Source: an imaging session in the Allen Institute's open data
# The top of visual cortex changes crew when the picture changes

Just beneath the surface of one mouse's primary visual cortex, excitatory neurons work in shifts. While small spots flash on a screen, about 80 cells are busy for minutes on end. When photographs replace the spots, those cells fall nearly silent and about 130 others take over. A film brings in a third group. A small patch of moving stripes and a full screen of the same stripes bring in a fourth and a fifth. Even a blank screen has its own cells. When the spots, stripes or film return, 20 to 45 minutes later, their groups return with them.

I call these groups crews. The word describes who is active when, and does not imply separate cell types. The main result is that how hard a cell works for one of these stimuli says almost nothing about how hard it will work for another.

## The circuit and the experiment

Signals from the eye pass through the thalamus and enter visual cortex mainly in layer 4. Pyramidal cells in layers 2 and 3 combine that input with excitation from their neighbours, local inhibition and feedback from other areas. They send the result to higher visual areas. This session sampled the uppermost of these cells, in six planes from 50 to 130 micrometres deep, where the almost empty layer 1 gives way to layer 2. The top plane held 31 cells, and each of the lower four held more than 150. There were 759 in all, with cells seen in more than one plane counted once.

The cells carried the calcium indicator GCaMP6s, which brightens after spikes, and were imaged six times a second for 59 minutes as part of the Allen Institute's V1 Deep Dive project. Activity is given as the percentage rise over resting fluorescence, with changes in the glow of the surrounding fibres subtracted. The resting level includes that glow, which shrinks the percentages.

The mouse, a six-month-old female, had no task and moved only about 5% of the time. She saw five kinds of stimulus, each in two blocks. Drifting stripes, or gratings, either filled the screen or appeared in a patch 30 degrees wide. Scattered bright and dark spots changed about three times a second. So did photographs, twelve in one block and 118, including those twelve, in the other. A 30-second film ran 30 times. The screen also stayed grey for five minutes.

## 1. Each stimulus has its own crew

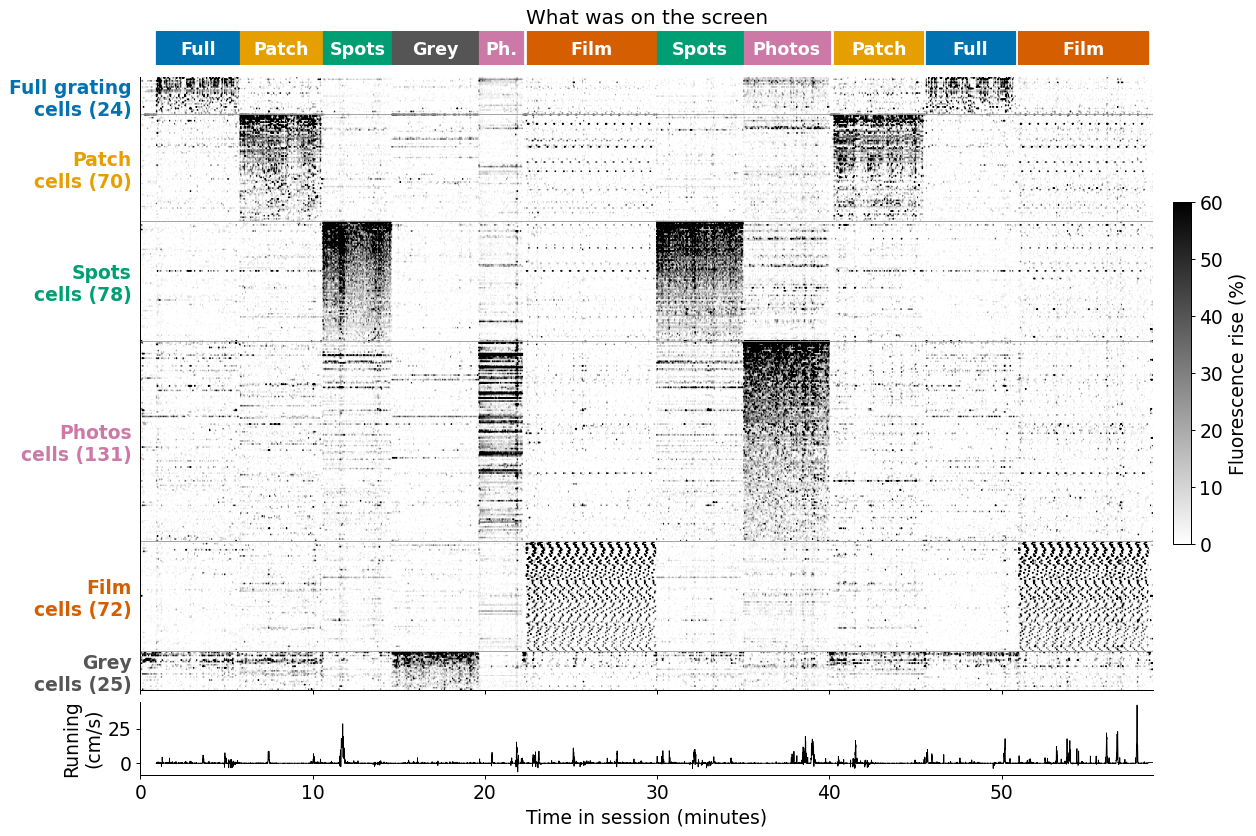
Each row above is one cell, darker when active, and "Ph." marks the block of twelve photographs. A cell belongs to the crew of the stimulus that drove it most in the first block, provided it averaged more than 7% there while the mouse sat still. For photographs, the first half of the larger block decided membership and its second half served as the repeat. By this rule 400 cells, or 53%, had a crew: 131 for photographs, 78 for spots, 72 for the film, 70 for the patch, 24 for the full-screen grating and 25 for grey.

In the repeats, 356 of the 400 cells kept their favourite. The five visual crews averaged 22% during their own stimulus and 1.6% during the other four. One second of population activity identified the kind of stimulus 98 to 100% of the time.

The division does not depend on where the line is drawn. Across all 759 cells, activity during one presentation correlated at 0.87 to 0.96 with activity during its repeat. Between different visual stimuli the correlation lay between −0.10 and 0.14. The pattern held in both the shallower and the deeper cells. Slow drift cannot explain it, because the crews came back.

Crews depend on the particular pictures, not just their kind. The two photograph blocks correlated at only 0.56, rising to nearly 0.9 for the twelve pictures they shared. The two halves of the film correlated at less than 0.1, as little as different stimuli did.

The changeover was quick. Spot and photograph crews reached half their opening peak within 0.3 to 0.7 seconds of a block's start. They then eased off but kept working. Spot cells fell from about 49% in the first ten seconds to about 29% after the first minute.

Other work has shown that the category of a stimulus can be read from mouse visual cortex, and tends to be read best from the upper layers (Esfahany and colleagues, 2018, eNeuro). Here the reason is plain: largely different cells are active. The likely mechanism is a high effective threshold, set partly by inhibition, which only the cells best matched to the current input can cross. The indicator favours bursts over single spikes, which probably sharpens the division.

## 2. Overlap is near chance overall, but not for every pair

Such a clean division suggests rival teams that suppress one another. The overall overlap gives that idea little support. Of the most active tenth of cells for one stimulus, 82% were in the top tenth again in its repeat, and 11% were in the top tenth for a different stimulus. Random draws would share 10%. Likewise, 84 cells passed the 7% mark for two or more visual stimuli, against 92 expected by chance. With a more lenient mark the overlap fell modestly below chance. The crews look separate mainly because each is small.

That average hides opposite tendencies. Photographs shared twice as many cells with the full-screen grating as chance predicts, and about 1.4 times as many with spots. The film shared half the chance number, or fewer, with either photographs or spots.

The crews had no territories. Neighbouring crew cells shared a crew 23% of the time, against 21% by chance, and the mixture did not change detectably with depth.

Averages over minutes do hide some brief responses. About a quarter of the cells in visual crews, 91 of 375, rose by more than 30% to at least one item of another kind. Half of the full-screen grating cells answered some photograph that strongly. Yet the two kinds of natural scene shared very little. Only 7 of the 72 film cells answered any photograph that strongly, and only 5 of the 131 photograph cells answered any moment of the film.

The spot cells show what this means for the receptive field, the region of space a cell responds to. Spots revealed a field in 73 of the 78 spot cells, and about half of those answered both bright and dark. The typical spot cell reached 54% after its best spot, half of it left over from earlier spots, but only 3% for its best moment of film and 1% for its best grating. Conversely, spots revealed a field in only 5 of the 72 film cells. The cells that are easiest to map are mostly not the ones that carry the film.

My guess is that each cell needs a particular combination of shape, surroundings and speed of change. Spots and photographs jump three times a second, whereas gratings and film mostly glide. That cannot be the whole story, since spots and photographs share a tempo and still recruit mostly different cells.

## 3. Enlarging a grating silences many cells and recruits others

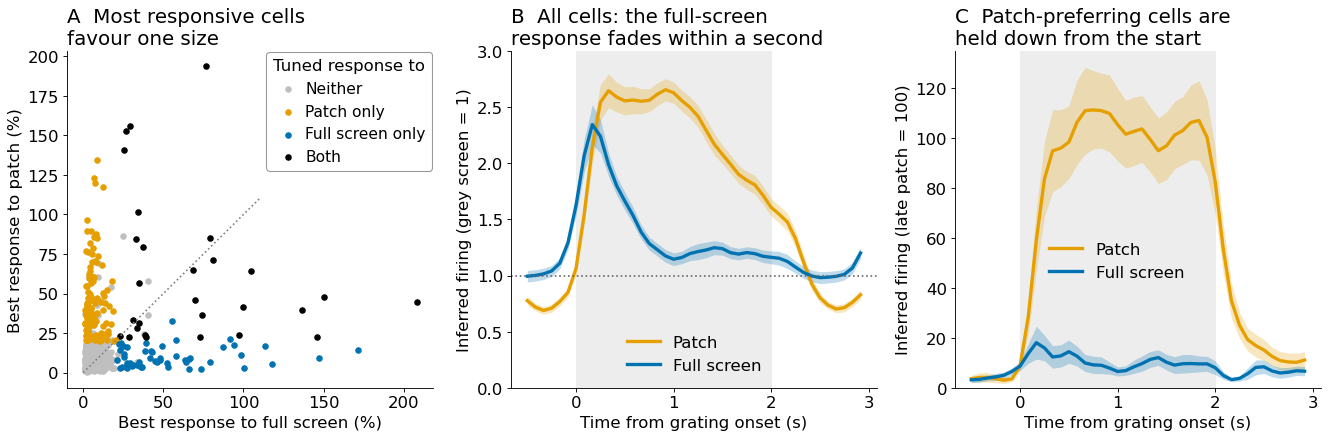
The patch drove a tuned response above 20% in 154 cells, and the full screen did so in 81 (panel A). Only 29 cells did both. That exceeds the 16 expected by chance, so the two grating populations are related. Those shared cells kept their preferred orientation across sizes, typically to within about 7 degrees.

The whole population averaged about 4% during the patch and 2% during the full screen. The ratio was the same early and late in the session, although the order of the blocks was reversed, and it held when the mouse was still. Cells that answered a patch strongly in the first block later gave 43% to that patch and 10% to the same grating at full size. Four in five lost more than half their response.

Some cells went the other way. The 75 cells that answered the full screen strongly later gave 53% to it and 25% to the matching patch.

Averaged over all cells, the full-screen response was a brief burst (panel B). In the first third of a second, firing inferred from the calcium signal was about twice the grey-screen level for both sizes. Between one and two seconds, it was still 2.1 times that level for the patch but only 1.2 times for the full screen. Individual cells reached half their peak brightness in a median of 0.4 seconds for the full screen and 0.7 seconds for the patch.

Little of that burst came from the patch-preferring cells, which were held down from the start (panel C). The full screen drew only a quarter of their patch response in the first third of a second, and a tenth later on. Cells tuned to the full screen supplied about 70% of the burst, and they kept firing to their favourite grating while their responses to others faded.

The patch cells' loss looks like surround suppression. Somatostatin-expressing inhibitory cells prefer large gratings and are thought to supply much of it (Adesnik and colleagues, 2012, as summarised by Millman and colleagues, 2020, eLife). No inhibitory cells were recorded here.

Geometry probably contributes too. Patch responses varied by about 30% with the position of the eye, while full-screen responses did not. Some apparent full-screen specialists may simply look beyond the patch's rim, and some patch cells may respond to the rim itself.

## 4. Film cells fire in a sequence that almost never fails

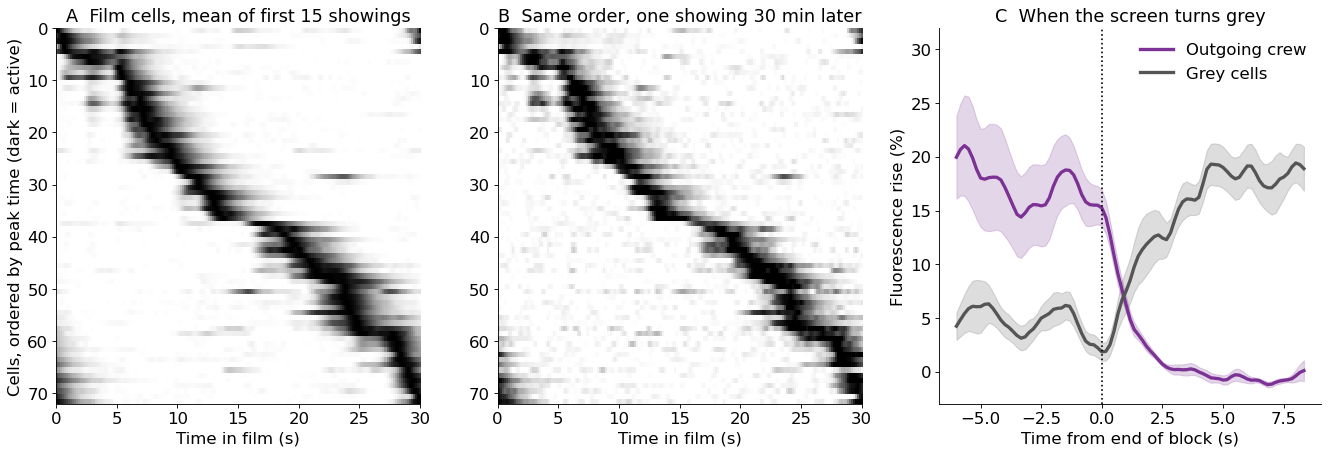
Most film cells had one main moment in the film (panel A). The typical cell roughly doubled its brightness and stayed above half its peak for about three seconds, a figure that includes the indicator's slow decay. Together the cells covered nearly the whole 30 seconds, with thin stretches near 3 and 16 seconds.

A single showing half an hour later looks almost the same as the earlier average (panel B). The typical film cell's trace correlated at 0.92 between individual showings. In the second block, cells reached at least half their earlier response on 98% of occasions, and 67 of the 72 peaked within half a second of their earlier time. These 72 cells alone gave the position in the film to within half a second 92% of the time. All 759 cells together managed 94%.

Repetition changed the strength of the sequence. The crew averaged about 21% on the first two showings and 14% by the fifteenth. It was back at 19% after a 21-minute break, when a wider pupil also suggested greater arousal.

Cortical neurons are often described as noisy, but these cells, the most strongly driven by the film, were highly dependable. The order most likely comes from the film itself, as each cell's preferred feature passes through its field. Nothing here shows that one cell triggers the next.

## 5. A small crew works when there is nothing to see

The 25 grey cells were 3% of the population, yet they supplied about a quarter of its inferred firing on a blank screen. In separate grey periods, before the first stimulus and between blocks, they averaged 16%. During the five stimuli they averaged between 2.5 and 7%.

When a block ended, the outgoing crew's signal halved in about 0.7 seconds (panel C above). The grey cells climbed more slowly, from 5% to 18%, getting halfway in about 1.5 seconds and levelling off after four or five. They rose at all six block endings that were followed by a long pause. As a group they remained active through the five minutes of grey, so this is more than a brief response to a stimulus switching off.

Gratings pushed them down trial by trial. They stood at 3% at the end of a full-screen grating, compared with 11% on the eight trials when a blank took the grating's place. They recovered to 9% in the one-second gap before the next trial.

Cells suppressed by contrast have long been reported as 1 to 5% of visual neurons. In mouse visual cortex, inhibitory cells expressing the peptide VIP are a major source (Millman and colleagues, 2020). The cells here were labelled by an excitatory marker, which suggests that some pyramidal cells behave the same way. They may have a steady drive that stimulus-evoked inhibition normally holds down.

This was the least stable crew, with only 15 of the 25 still preferring grey in the separate periods. A grey screen also has edges, and some of these cells may respond to that unchanging scene.

## 6. Movement and slow swells add most to cells already working

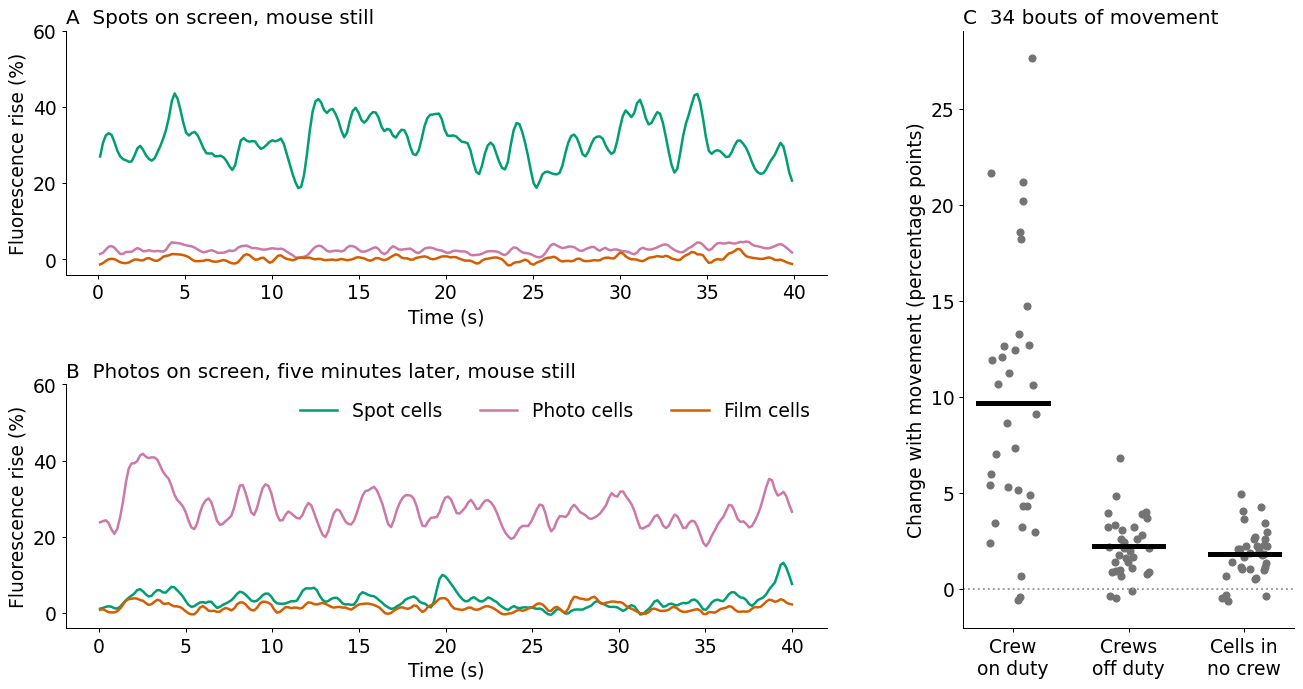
Even in a motionless mouse, the working crew did not hold a steady level. During spots and photographs it swelled and sagged over seconds, with no fixed rhythm (panels A and B). Between the low and high phases of the surrounding tissue's activity, spot cells went from 25% to 36% and photograph cells from 23% to 31%. Off-duty crews, mixed among them in the same tissue, moved by only one to three points. That difference argues against brain motion or stray light as the cause.

Crew members on opposite sides of the imaged area swelled together, with correlations of 0.6 to 0.7. The pictures explained little of the timing, since repeats of the same photograph sequence gave swells that correlated at only 0.25. The pupil followed the tissue's swells loosely, at 0.3 to 0.5, which points to a link with arousal. In the surrounding fibres, the swells were two to three times larger during flashing stimuli than on grey. Their source is unknown.

Movement acted in a similar way (panel C). Across 34 bouts, typically four seconds long, the pupil widened by a quarter and the crew on duty rose from 21% to 30%. Off-duty crews rose from 1.6% to 3.8%, perhaps partly through leftover glow. The working crew gained more in 32 of the 34 bouts. Movement did not change which crew dominated, and it raised the film crew by about 30% over its level at the same moments of the film in stillness.

Inferred firing rose by a similar factor in both groups, 1.9 on duty and 1.7 off duty, so movement may act largely as an amplifier. Shared fluctuations in visual cortex are known to combine such a gain with an added offset (Lin and colleagues, 2015, Neuron), but any offset here is uncertain. One candidate mechanism is that VIP cells, which are active during locomotion, inhibit somatostatin cells and so release pyramidal cells, although that account fits darkness better than visual stimulation (Dipoppa and colleagues, 2018, Neuron).

## 7. The quiet half carries weaker signals

The 359 cells without a crew were not simply unresponsive. Eighty-three of them rose by more than 30% for some particular grating, spot, photograph or moment of film. Individually most were unreliable, with a typical correlation of 0.07 between film showings. Together they still gave the position in the film to within half a second 76% of the time. The glow around them did just as well, however, so some of that information may be borrowed. Their inferred firing managed 54%, against 4% by chance.

Only 14 of all 759 cells showed no dependence on any stimulus, but the glow around every cell also passed this test. By the stricter standard of inferred firing, 54 showed none, or 7%. Their signals stood only half as far above the noise as those of other cells, so some may have been too faint to judge. The true number of unresponsive cells is probably higher, because faint responses can leak in and cells that never fired may not have been detected at all.

## What this suggests about layer 2

In this one small volume, in one hour, the stimulus decided which few cells worked hard, and the animal's state adjusted how hard. Each stimulus strongly engaged between about 3 and 17% of the cells as its crew, over a broad background of weak responses. An experiment using only full-screen gratings would have missed most of the strongest responders.

The session cannot say whether crew membership lasts for days, whether crews differ in genes or targets, or whether deeper layers divide the work as sharply. It also used only one film. My guess is that a second would recruit different cells, as the two halves of this one did, and that many of the quiet cells belong to crews for scenes this mouse was never shown.

